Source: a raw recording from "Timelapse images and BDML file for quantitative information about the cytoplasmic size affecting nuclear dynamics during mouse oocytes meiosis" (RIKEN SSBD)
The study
The authors followed live mouse oocytes with normal, experimentally halved or doubled cytoplasm through meiosis I by 3D confocal time-lapse, to test whether cytoplasm size matters for the acentrosomal spindle and chromosome alignment.

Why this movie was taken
It is one of several kinetochore-tracking recordings made to compare cytoplasm sizes; this oocyte had its cytoplasm halved. Magenta: chromosomes (H2B-mCherry). Green: kinetochores (2mNeonGreen-CENP-C). Single panel, about 27 µm wide (0.104 µm per pixel), showing the chromosome region and not the whole cell. There are 31 frames, 3 min apart as listed by the archive, 0 to 90 min from the first frame shown. This may be only part of meiosis I, and the time of nuclear envelope breakdown is not recorded. Each frame is a lightly smoothed maximum projection of 17 planes 1.5 µm apart, so depth is lost; contrast is fixed per channel. The spindle is unlabelled and may be seen side-on, tilted or end-on. The files were numbered backwards in time (inferred) and were reversed to play forward. Black edge strips appear to be padding from drift correction.

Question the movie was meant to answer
How are the chromosomes and kinetochores arranged, and how do they move over time, in an oocyte with halved cytoplasm?

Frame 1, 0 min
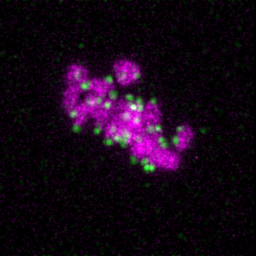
The oocyte is in late prometaphase or metaphase of meiosis I, with most of its chromosomes gathered into a band but alignment still incomplete. A mouse oocyte carries 20 bivalents, each a pair of homologues held together by crossovers and sister cohesion. H2B-mCherry marks their chromatin, and CENP-C marks the kinetochores, where microtubules attach. Each homologue's two sister kinetochores normally act as one unit, so a correctly attached bivalent is stretched with its two kinetochore pairs facing opposite poles. In other work, the unseen spindle is known to assemble without centrosomes, from microtubules organised around chromosomes and by acentriolar organising centres. Halving the cytoplasm tests whether a smaller supply of spindle components changes how well this machinery aligns chromosomes.

Here the bivalents crowd into a ragged band about 16 µm long. Many kinetochores sit along its two long edges, as expected if bivalents are already bioriented across a spindle lying roughly perpendicular to the band. Kinetochores turned outward like this also argue against early prometaphase, when sibling oocytes in this dataset show them gathered on the inner side of the chromosome mass. Others overlie the chromatin, either because those bivalents are tilted or because depth is collapsed. Two chromatin masses stand apart, one beside the band and one near its end, and are probably bivalents still to be aligned. Closely spaced CENP-C doublets may be sister kinetochores or merely neighbours in projection.

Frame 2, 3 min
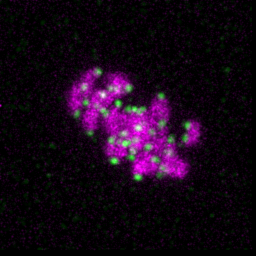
The oocyte is still congressing its bivalents, and one of the two outliers appears to have been drawn in. The chromatin mass that stood beside the band has moved about 1.5 to 2 µm toward it and now touches the group at one end. This is probably microtubule-driven, by kinetochore attachments or by motors pushing on the arms, although overlap in depth could also make it look joined. The other outlier remains separate. Its two CENP-C signals, about 1.4 µm apart, again both lie on the side facing the band, so it has probably not yet become stretched between opposite poles, though a tilted bivalent could look similar.

Within the band, kinetochores have shifted and fewer line the lower edge, while more overlie chromatin. Bivalents are therefore probably still tilting and readjusting their attachments, which weakens the earlier hint of widespread biorientation across one axis. At 3 min intervals, individual kinetochores in the crowd cannot be matched reliably.

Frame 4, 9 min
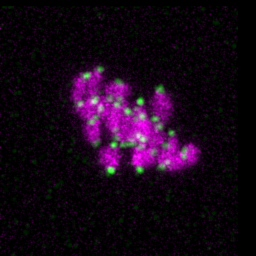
The oocyte is bringing in its last visible outlier while several bivalents show clearer signs of biorientation. The outlier stayed apart until 6 min, then reached the end of the band by 9 min, moving roughly 1 µm relative to it. Its two CENP-C signals closed from about 1.4 to 0.6 µm and still both face the group. It has therefore probably joined the band before biorienting, perhaps carried laterally along microtubules, although tilt or overlap in depth could mimic this.

At least three bivalents around the band now carry kinetochores at opposite ends, about 2.5 to 3.5 µm apart and along similar axes, as expected if microtubules pull the homologues toward opposite poles. This strengthens the biorientation reading I weakened at 3 min. Because these bivalents lie oblique to the band, the spindle is probably not perpendicular to it, as first suggested. Their staggered positions suggest that biorientation is running ahead of full alignment.

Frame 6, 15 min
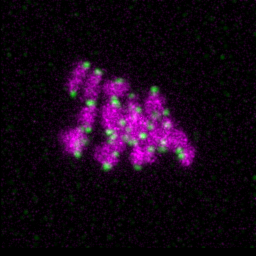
The oocyte is biorienting bivalents without yet holding them on one plate. By 12 min the crowded end of the band has loosened, and by 15 min it shows at least three slender bivalents with CENP-C at opposite ends, about 2.8 to 3.4 µm apart and nearly parallel. That persistent shared orientation strengthens the view that microtubules are pulling homologues toward opposite poles while crossovers and cohesion hold them together. Two of these bivalents lie almost end to end along the inferred spindle axis, so biorientation is still ahead of alignment.

Alignment also reverses locally. Between 12 and 15 min a compact chromatin mass separates from one of these bivalents and shifts outward by roughly 2 µm, perhaps through unbalanced pulling or a changed attachment, though turning in depth could contribute. At the opposite end, the former outlier stays attached to the group, but its CENP-C pair remains about 0.6 to 0.7 µm apart on the inward side, so its biorientation is still unconfirmed.

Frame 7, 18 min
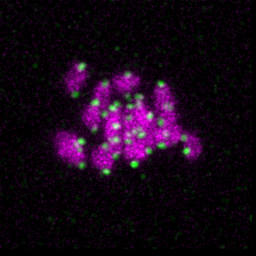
The oocyte is still trading gains in alignment for losses, so its bivalents seem to be held in a dynamic balance of forces, not yet locked on a plate. The two bivalents that lay end to end now overlap side by side: the outer one has slid about 1.3 µm toward the group, while both apparently keep CENP-C at opposite ends, roughly 3 µm apart. This is probably congression while bioriented, with unequal microtubule forces shifting the whole bivalent along the spindle axis.

Its former neighbour keeps a similar span, about 3 µm, but is left isolated. The compact mass that moved outward by 15 min is now clearly separate, with its CENP-C signals along the inward face and its chromatin bulging outward. Another bivalent has also lost chromatin contact with the group's edge. At the opposite end, the former outlier's CENP-C pair has widened from about 0.6 to 1.4 µm, possibly early stretching, but it showed this spacing before, so tilt remains plausible.

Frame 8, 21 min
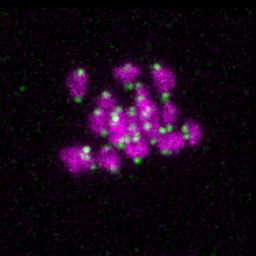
The oocyte's bivalents lie further apart in projection while more of them settle along a shared axis, so biorientation has still not produced a visible plate. One bivalent at the group's edge has slid outward by roughly 1 to 1.5 µm and lost most of its chromatin contact. Its CENP-C signals stay at opposite ends, now about 3.1 µm apart instead of roughly 2.4. Unequal microtubule forces have probably shifted it along the spindle while it remains under tension, though some of the added span could be reduced tilt. A neighbouring bivalent has also moved outward, with CENP-C at opposite ends about 2 µm apart.

The isolated bivalent keeps most of its span, about 2.8 µm, and moves slightly inward, so these movements are not one collective drift, although a spindle turning in depth could still shift bivalents by different amounts. The compact mass has also shifted toward its neighbour, but its CENP-C signals remain on one face. The former outlier's pair has closed from 1.4 to about 0.9 µm, weakening my suggestion of early stretching.

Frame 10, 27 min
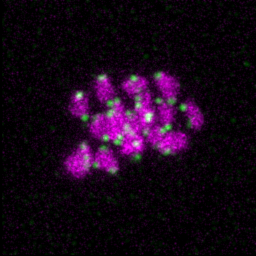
The oocyte has probably brought another bivalent under bipolar tension, while bivalents still shift along the shared axis. The former outlier's CENP-C pair widens from about 0.9 to 2.2 µm by 24 min and is still about 1.9 µm apart at 27 min. Its chromatin thins into an arc bowed away from the group, as expected if the homologous kinetochores are being pulled apart while crossovers hold the arms together. This is the strongest sign yet that it is biorienting, although it has lost contact with the group.

At the opposite side, two neighbouring bivalents move in opposite directions: the isolated one travels inward by about 2 µm, mostly after 24 min, while another slides outward by nearly 2 µm and emerges from the group. Both keep CENP-C at opposite ends, so each may be moved by its own imbalance of microtubule forces, although a spindle tilting in depth would also carry bivalents at different depths opposite ways. The isolated one's span has fallen to about 2.3 µm, which fits some tilt. The compact mass carries four CENP-C signals spread over about 2 µm, so it is probably two bivalents overlapping in projection and not one being stretched.

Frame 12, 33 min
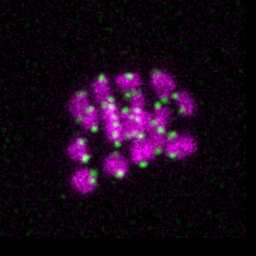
The oocyte's bivalents spread further along the shared axis in projection, even though many look bioriented. The chromosome group lengthens along that axis from about 10.5 to 12.5 µm. The compact mass resolves into two bodies by 33 min, and two of its four CENP-C signals go with each, as expected if two bivalents had overlapped. One body holds its signals about 1.8 µm apart at opposite ends, while the outer one has both on its inward face, about 0.8 µm apart, so its attachment remains uncertain. A single bivalent splitting into homologues is possible but less likely, given their size.

Nearby, another bivalent leaves the group and shifts sideways by about 1 µm after 30 min, settling parallel to its neighbour and keeping CENP-C at opposite ends. Its orientation apparently survives the move, probably because microtubules still pull both homologues. The former outlier keeps a span of roughly 1.6 to 2.2 µm, supporting biorientation. The spreading may be real slippage along the spindle or a plate tilting in depth: one bivalent's span shrinks from 2.5 to 2.1 µm as tilt predicts, but another holds near 3 µm.

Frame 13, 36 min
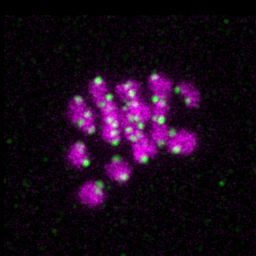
The oocyte's bivalents remain spread along the shared axis in projection, and the least securely attached one is drifting further away. Relative to its nearest neighbour, the outermost bivalent moves about 0.9 µm outward. Its two CENP-C signals stay close, about 0.7 to 0.8 µm apart, on the side facing the group, so it shows no sign of biorientation. Those kinetochores trail the chromatin, which argues against simple kinetochore-led pulling toward a pole on that side. Microtubules or motors may be pushing its arms, though tilt remains possible.

At the opposite edge, another bivalent apparently moves inward by a similar distance and merges with the group, probably congressing. The remaining bivalents line up more clearly in parallel columns, several still with opposed CENP-C signals. They may occupy different positions along the spindle, or they may belong to one plate seen at a slant: two clearly opposed bivalents now span only about 1.8 and 2.0 µm, each slightly less than at 33 min, while the group broadens. The former outlier keeps its span of about 1.6 µm. Part of the smaller motion is a shared turn of about 5 to 10°, perhaps of the spindle or the whole oocyte.

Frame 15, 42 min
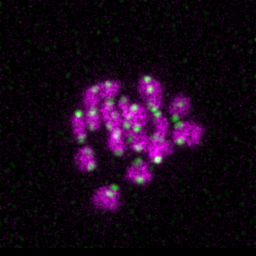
The oocyte's bivalents change neighbours but largely keep a shared orientation, and in projection they now reach their widest spread so far. Mostly after 39 min, bivalents nearest the outermost one shift sideways one way, while some at the opposite edge shift the other way, by roughly 1 to 2 µm. Their kinetochore axes turn little by comparison, so an in-plane turn of the spindle cannot explain this; it may be rolling or tilting in depth while microtubules keep the homologues opposed. Tilt also fits the spans: two clearly opposed bivalents measure only about 1.8 to 1.9 µm while the group covers about 12 µm along the axis, so the apparent stagger may partly be a slanted plate. One slender bivalent separates from its neighbour with CENP-C at opposite ends, about 2.5 µm apart, as expected under bipolar tension.

The former outlier becomes rounder and moves about 2 µm closer to a neighbouring bivalent. Its CENP-C span dips to about 1.1 µm, then reaches 1.4 µm, with one signal now over the chromatin. It has either tilted or lost tension, which weakens my earlier claim of biorientation. The outermost bivalent still keeps both signals on its inward face, about 0.8 µm apart, and remains detached.

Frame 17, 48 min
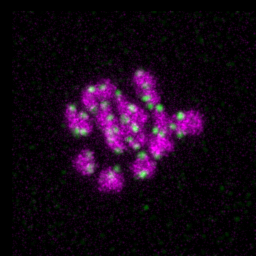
The oocyte has started to recover its most poorly attached bivalent. The outermost bivalent moves about 1.9 µm toward the rest of the group, about half of it by 45 min and half after. Both its CENP-C signals stay toward the inward side, about 0.9 to 1.2 µm apart, so they now lead the chromatin. This fits kinetochores being carried inward along microtubules before biorientation, though pushing on the arms or motion in depth could contribute.

The former outlier also moves inward, by roughly 1.6 µm by 45 min. By 48 min its chromatin can't be separated from its neighbours, so it has either rejoined the group or merely overlaps them; its biorientation remains unresolved.

At one side, two bivalents lie next to each other, apart from the main group, with opposed CENP-C signals about 2.4 and 1.7 µm apart. They probably remain under bipolar tension, so inward recovery is selective and not a collective compaction. The chromosomes still show no edge-on plate, but a slanted one would look much like this.

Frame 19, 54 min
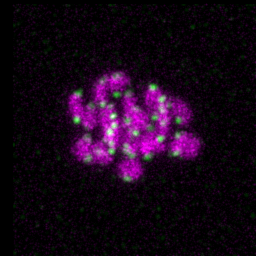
The oocyte is recovering its least securely attached bivalent, while the whole chromosome group turns. Many bivalents turn together by about 15° while largely keeping their relative positions, so the spindle or the whole oocyte has probably rotated. Beyond that turn, the outermost bivalent moves roughly 2 µm inward and now touches the group. Its kinetochores were leading at 51 min, consistent with transport along microtubules, but by 54 min its CENP-C signals can't be told from its neighbours', so biorientation is unconfirmed. A bivalent protruding at the other end of the shared axis also shifts inward by about 1 µm, probably congressing. The group narrows along that axis from nearly 11 to about 9 µm, which could be congression, reduced tilt or both.

At the group's side, one chromatin mass resolves into two bodies, each with two CENP-C signals about 1.9 µm apart. These are probably two bivalents that had overlapped, perhaps including the former outlier, and not separating homologues. Their chromatin bows outward from the kinetochores, as expected if both bivalents are stretched along the spindle's outer surface, though tilt could contribute.

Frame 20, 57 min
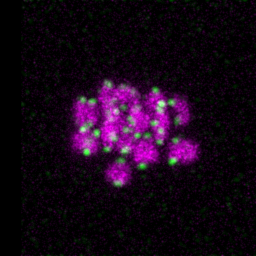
The oocyte keeps its bivalents stretched along the shared axis while they shift sideways against one another. The bivalent protruding at the end where the outermost one was recovered has moved about 1.3 µm sideways and lost its chromatin contact. It carries CENP-C at opposite ends, roughly 2.4 µm apart, as it did at 54 min and, at about 2 µm, in the frames since 36 min. It therefore probably bioriented long before this move, and its contact at 54 min was overlap or temporary.

Its larger neighbour now has one CENP-C signal projecting beyond the chromatin, apparently about 3.2 µm from its partner, as expected when kinetochores are pulled ahead of the arms. The two bowed bivalents at the group's side keep opposed signals, each about 2.1 µm apart, which supports their biorientation.

The bivalents at the far end of the axis move inward by up to about 1 µm, probably congressing. They also shift sideways, opposite to the protruding bivalent, while several kinetochore axes barely turn, so the spindle may be rolling or tilting. If it is tilted, the bivalents' apparent stagger along the axis is exaggerated.

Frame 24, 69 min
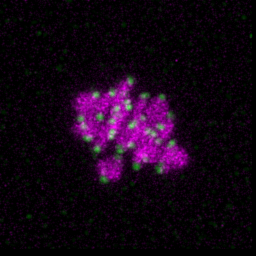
The oocyte is drawing its bivalents into a tighter group, and its spindle is probably turning back toward a side-on view. By 63 min the two bowed bivalents at the group's side have moved in and their chromatin touches it, although overlap in depth could add to this. The lower one still carries opposed CENP-C signals, about 2.1 µm apart at 57 to 63 min and 3.1 µm by 69 min, if I have matched them correctly.

The protruding bivalent first slides outward by about 1 µm at 60 min, then returns by 66 min. Its span grows from about 2.0 to 2.8 µm. Two separate bivalents lengthening together while the group narrows along the axis, from about 11 µm at 60 min to 9 µm, is what reduced tilt would give, though rising tension could contribute.

Mostly after 63 min, kinetochore axes and chromatin columns turn together by roughly 30 to 40°. The spindle or whole oocyte has therefore probably rotated, carrying the bivalents with it. Many kinetochores still overlie the middle of the group, as expected if some tilt remains or bivalents are staggered along the spindle.

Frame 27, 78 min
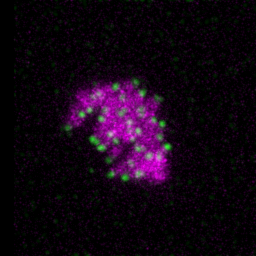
The oocyte reaches a metaphase arrangement: its bivalents form a bent band, with kinetochores increasingly along its two long edges. The bivalent protruding from one side at 69 min shifts sideways relative to the group, mostly between 72 and 75 min, and its chromatin joins the neighbouring cluster. The slender bivalent projecting from the opposite side is also absorbed by 78 min. Both have probably congressed, although rolling or tilting of the spindle could add overlap.

By 78 min, several CENP-C signals lead the chromatin along both edges, as expected if microtubules pull homologues toward opposite poles across the band. The band is still about 7 µm deep, more than twice the usual 3 µm span of a stretched bivalent, and many kinetochores overlie its middle. Yet its spread across the short axis matches that of a normal-sized oocyte's metaphase plate filmed the same way, so its depth probably reflects the plate's bend, leftover tilt and modest stagger, not failed alignment. At one end, chromatin swings away from the main group by 75 min, opening a gap, so the gain in alignment is uneven.

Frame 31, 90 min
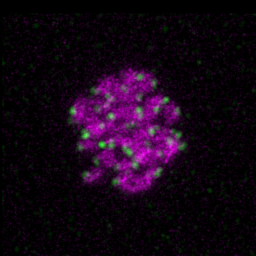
The oocyte holds its metaphase band to about 84 min and by 90 min has probably entered anaphase I. At 84 min the band opens into parallel columns of chromatin, several capped by opposed CENP-C signals, but it is still only about 7 µm deep. An outward-bowed bivalent at its lower end keeps a span of 2.6 to 2.9 µm through 87 min, as expected if microtubules pull against crossovers that still hold. By 87 min the group has broadened to about 9 µm, through tilt or early loosening.

Between 87 and 90 min the chromosomes change character. The group becomes round and about 10 µm deep, and its brightest chromatin dims by about 14%, the largest step of the recording, while total H2B signal holds, so chromatin has spread out and not bleached. The bowed bivalent's span grows to 4.4 µm, and a slender bivalent that was continuous at 87 min leaves a small CENP-C-capped piece beyond a gap. Tilt would shorten spans as it widened the group; here both grow. A doubled-cytoplasm oocyte filmed for the same study showed this broadening 3 min before two chromosome sets drew apart. Separase, which cleaves the cohesin holding homologues together (PMC12017502), has therefore probably been activated. Two separate sets are not yet visible, so this is onset at most.

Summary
In meiosis I, microtubules pull a bivalent's homologous kinetochores toward opposite poles, while crossovers and cohesion resist and create tension. This recording covers roughly the last 90 min before that link gives way. At 0 min bivalents form a ragged band with two outliers, both apparently gathered in by 9 min. From 9 to 15 min several bivalents carry CENP-C at opposite ends, about 3 µm apart, along a shared axis. The group then broadens along that axis, from about 8 to 12 µm by 42 min, into parallel columns. Two well-resolved bivalents span only 1.7 to 2 µm around then and about 3 µm once the group narrows, so much of the stagger is probably a plate tilted in depth. The outermost bivalent drifts away by 36 min but rejoins or overlaps the group by 54 min. From 63 to 84 min the group turns by 30 to 40° and narrows to a band about 7 µm deep, comparable to a control oocyte's plate. Between 87 and 90 min chromatin abruptly spreads, one bivalent's span jumps to 4.4 µm and another appears to split: probably the onset of anaphase I.

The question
The movie answers this partly. In this oocyte many bivalents appear bioriented, with opposed kinetochores and near-parallel axes, and form a band seen nearly edge-on at 0 and at 75 to 84 min. In between they look scattered, but shrinking spans point to tilt, so real misalignment is hard to separate from viewing angle. Bivalents appear to shift by 1 to 2 µm over 3 to 6 min and also turn together; a poorly attached outlier can be recovered, as between 36 and 54 min, well before homologues separate. The 36, 69, 81 and 90 min frames show this best. Depth is collapsed, microtubules are unlabelled and crowded kinetochores cannot be followed reliably. Anaphase is inferred from one frame, though a doubled-cytoplasm oocyte showed the same change just before its chromosome sets parted. From one halved oocyte, without the time of nuclear envelope breakdown, nothing here can be attributed to halving.

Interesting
1. Span and spread move oppositely: two followed bivalents are shortest when the group is broadest (36 to 45 min) and lengthen as it narrows (60 to 69 min). A tilting plate explains this more simply than repeated loss and recovery of alignment, though one bivalent stayed near 3 µm at 33 min, so some stagger may be real. Confidence is moderate to high. Measuring spans and the plate in the original 3D stacks, with labelled poles, would settle it.

2. The outermost bivalent keeps both kinetochores facing the group: they trail as it drifts outward (36 min) and lead as it returns (45 to 51 min). It may switch from arm ejection to kinetochore-led transport before biorienting, and it is back about 36 min before the apparent anaphase onset. Confidence is low to moderate, because tilt could mimic this. Faster 3D imaging with CENP-E inhibition, plus cold-stable microtubule staining, could separate the mechanisms.

3. Some peripheral bivalents bow outward (54 min). In other work, mouse bivalents congress along the spindle surface to the rim of the future equator (PMC12457643), so their arms may lie outside the spindle while kinetochores attach within it. Confidence is moderate. One such bivalent spans 4.4 µm at 90 min, probably because its homologues are separating. 3D segmentation with labelled microtubules would test exclusion; one more frame after 90 min would test separation.

